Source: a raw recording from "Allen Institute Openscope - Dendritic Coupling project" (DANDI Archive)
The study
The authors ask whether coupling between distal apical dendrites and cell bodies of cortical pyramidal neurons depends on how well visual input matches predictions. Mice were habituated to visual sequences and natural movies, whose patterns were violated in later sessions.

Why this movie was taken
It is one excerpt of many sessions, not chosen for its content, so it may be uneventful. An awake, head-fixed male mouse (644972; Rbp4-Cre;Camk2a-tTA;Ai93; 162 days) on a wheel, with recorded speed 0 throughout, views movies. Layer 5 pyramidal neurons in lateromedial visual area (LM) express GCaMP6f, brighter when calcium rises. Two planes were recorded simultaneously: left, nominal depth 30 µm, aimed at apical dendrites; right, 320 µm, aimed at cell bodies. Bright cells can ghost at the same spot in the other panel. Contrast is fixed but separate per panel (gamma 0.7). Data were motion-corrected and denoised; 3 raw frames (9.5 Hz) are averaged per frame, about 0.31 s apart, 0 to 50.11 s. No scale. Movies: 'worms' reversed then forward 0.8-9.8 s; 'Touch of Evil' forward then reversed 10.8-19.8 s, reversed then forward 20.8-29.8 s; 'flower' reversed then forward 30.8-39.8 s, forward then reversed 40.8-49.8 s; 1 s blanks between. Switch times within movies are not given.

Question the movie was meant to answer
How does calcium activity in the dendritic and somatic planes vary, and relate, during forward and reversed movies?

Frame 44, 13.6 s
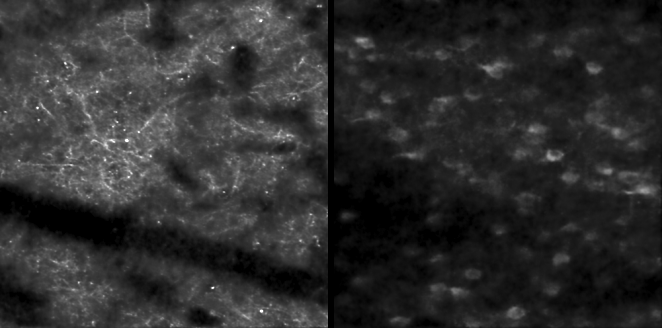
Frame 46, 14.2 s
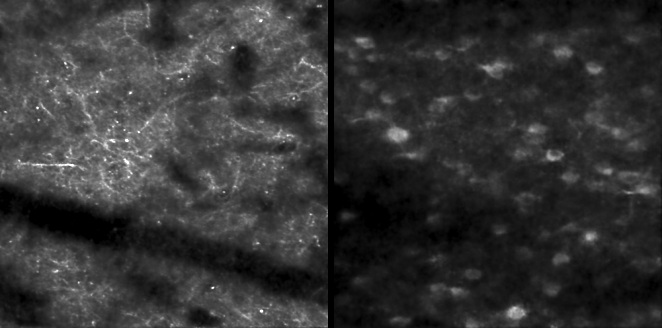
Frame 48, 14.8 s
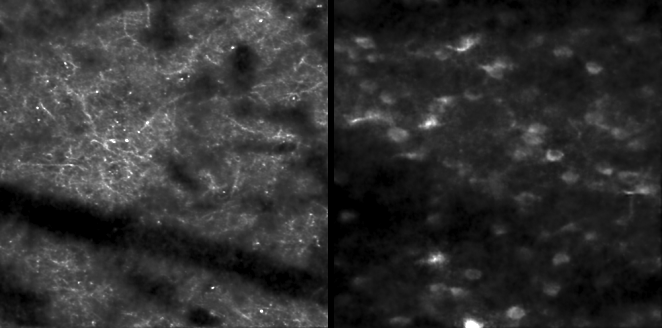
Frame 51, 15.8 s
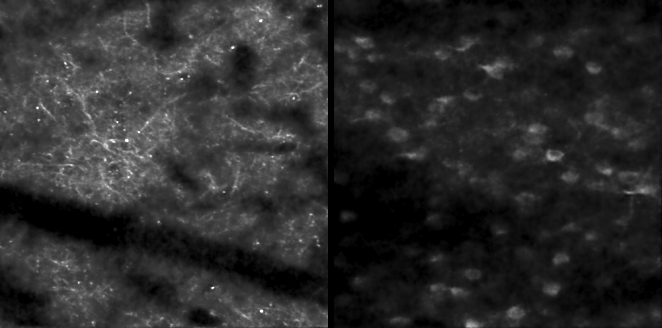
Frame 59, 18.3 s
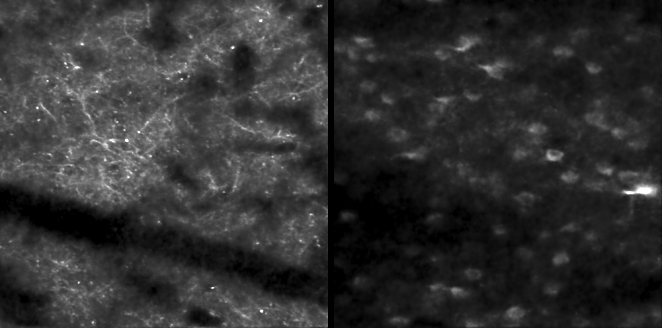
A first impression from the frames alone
Two somata repeat their burst times after movie onset, whether 'Touch of Evil' starts forward or reversed. Seen: the round soma is high at 11.7 and 14.2 s in the forward-first movie (onset 10.8 s) and again at 21.7 and 24.3 s in the reversed-first movie (onset 20.8 s), i.e. about +0.9 and +3.4-3.5 s both times. The corner soma is bright at 12.6 s and moderately bright again at 22.7 s, about +1.8-1.9 s. Inference: opposite playback gives different images at the same lag, so time since onset, or an onset-evoked sequence, fits better than frame content. If each half lasts 4.5 s (an assumption, since switch times are unknown), content locking needs a near-zero or negative response delay. The round soma's modest rise at 16.4 s would suit content locking, but no matching rise is noted near 26.3 s. This weakens the summary's view that nothing can be learned across playback orders. Only two presentations are available, the round soma had begun rising in the blank at 10.1-10.4 s, and spontaneous firing could align by chance.

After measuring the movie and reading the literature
Few cells fire soon after one film starts
In one mouse, 4 of 47 deep visual-cortex cells brightened at the same delays, about one to two seconds, after at least three of four showings of one film clip over two days, but only one showing was labelled as starting forward, and neither of two other mice with both start directions showed the match across directions.

The claim needs three tests: that the times are real, that they recur beyond chance, and that they follow elapsed time rather than frames. The third failed or was inconclusive. Neither of two other mice with opposite-direction starts matched across directions; in one of them the two reversed starts matched each other (0.31 over 0-3 s, p=0.001) while forward and reversed starts did not. Only one of the four starts in this mouse was labelled forward, and the record gives no frame indices or switch times.

The times are real. The round soma peaked 0.9 and 3.4-3.5 s after both 'Touch of Evil' onsets, and the corner soma at 1.8-1.9 s. The single movie does not prove a link: the round soma fired repeatedly from about 10 to 37 s, was rising in the preceding blanks, and shifted events gave as many matching cells by chance (p=0.37).

The recording made a day earlier in the same field supplies an independent test. There the clip began reversed twice. The corner soma fired at the predicted lag in 2 of 2 starts, the round soma's first burst in 2 of 2, its second in 0 of 2. Counting all cells, 4 of 47 had a common lag in at least three of four starts, against 0.8-1.5 expected (p from 0.003 to 0.035 by threshold and null), and 2 in all four, against at most 0.06. All six population pairs were positive, mean 0.23 against 0.02 for other pairs, though one pair was not significant (p=0.26). With the six strongest cells removed little was left.

What is seen, then, is a repeatable response in a few cells of one mouse, mostly within two seconds of this clip's start. The cause is untested. Opposite starts match as well as same starts in this mouse, and mirrored time gives at most 0.12, which leans towards elapsed time. Gaze was not available, and the corner soma once fired at the same lag after 'flower'.

Could processing make it? The panels are denoised, average three frames and show 8-bit contrast. This blurs times by about 0.3 s and may smear slow rises into the blank, but should not align events to a film onset on separate days. The main excerpt holds only two presentations of the clip, so choosing the excerpt and the cells could produce the original coincidence; the day-earlier starts guard against that for lags, not for direction. Motion and crosstalk are not supported.

The nearest opened paper, PMC8397750, reports stable movie-timed episodes of varying size in V1. New here is the LM layer 5 setting and, unproven, direction independence.

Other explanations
(1) Frame content, with the playback labels not meaning what they seem (similar opening images): about 35%, not testable here. For: in mouse 698808 the two reversed starts match (0-3 s 0.31, p=0.001), forward against reversed do not (0.10, 0.01; over 0-9 s -0.11, -0.21). Against: in the main mouse the opposite-start pairs (0.17, 0.33, 0.32) are no weaker than the same-start pairs (0.08, 0.23, 0.23). (2) Generic movie-onset, arousal or gaze response: about 15%; pupil and gaze unavailable. For: the corner soma fired at +1.8 s in one 'flower' start. Against: non-'Touch of Evil' sets give few or no common-lag cells. (3) Chance: enough for the main movie alone and for the round soma's second burst; about 8% for the two-day effect. (4) Mirror content with a palindromic clip: weak. Within-presentation mirror correlation is at most 0.06 with all cells, 0.10 without the two named cells. Time-reversed pairs reach 0.09 at 0-2.5 s latency in the three opposite-start pairs tested, and 0.12 in any pair at any circular shift. But reversal also reverses motion, so direction-selective cells could escape this test. (5) Motion, splice, saturation or crosstalk: not supported.

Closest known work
Nearest opened: PMC8397750 (passages): mouse V1, 'Touch of Evil' repeated over weeks; sparse episodes at fixed movie times with unstable size. Same: few timed events, stable across days, variable size. Left as new: LM layer 5 neurons, and a match that includes one start labelled forward against reversed ones, which is the untested part. PMC10619982 (passages opened): many visual-cortical responses to a scrambled film can be rearranged by frame, latencies about 74-91 ms in V1 and AM-PM, which favours content; scrambling, not reversal. Not opened, search abstracts only: PMC13496207 (intrinsic-timing ramps), PMC10212951 (response sequences in monkey visual cortex), PMC8397766 (drift of movie responses).

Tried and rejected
Went against the reading: within-movie chance test (p=0.37 and 0.11). Other mice, opposite starts: 660986 0.07 over 0-9 s (p=0.14), -0.11 over 0-3 s; 698808 as in rivals; 621603, two forward starts, -0.18 over 0-9 s and -0.23 over 0-3 s. Day-156 forward start against later days: -0.11 to 0.02, weak because the corner cell registers poorly there (r=0.70). Among 16 cells with a peak in the forward-first start, only 3 match that lag in at least 2 of 3 reversed starts. At 3-6 s pairs run from -0.19 to 0.25; at 6-9 s all six are positive (0.06-0.36) but other pairs also average 0.09. 'Flower' pairs across days -0.05 to 0.06 even for the same label order (0.00), so the method does not always find a repeat; 'worms' in the same order across days 0.28, so it can. Bottom soma (x182, y312) resembles the round soma in the main movie but is out of field on day 161.

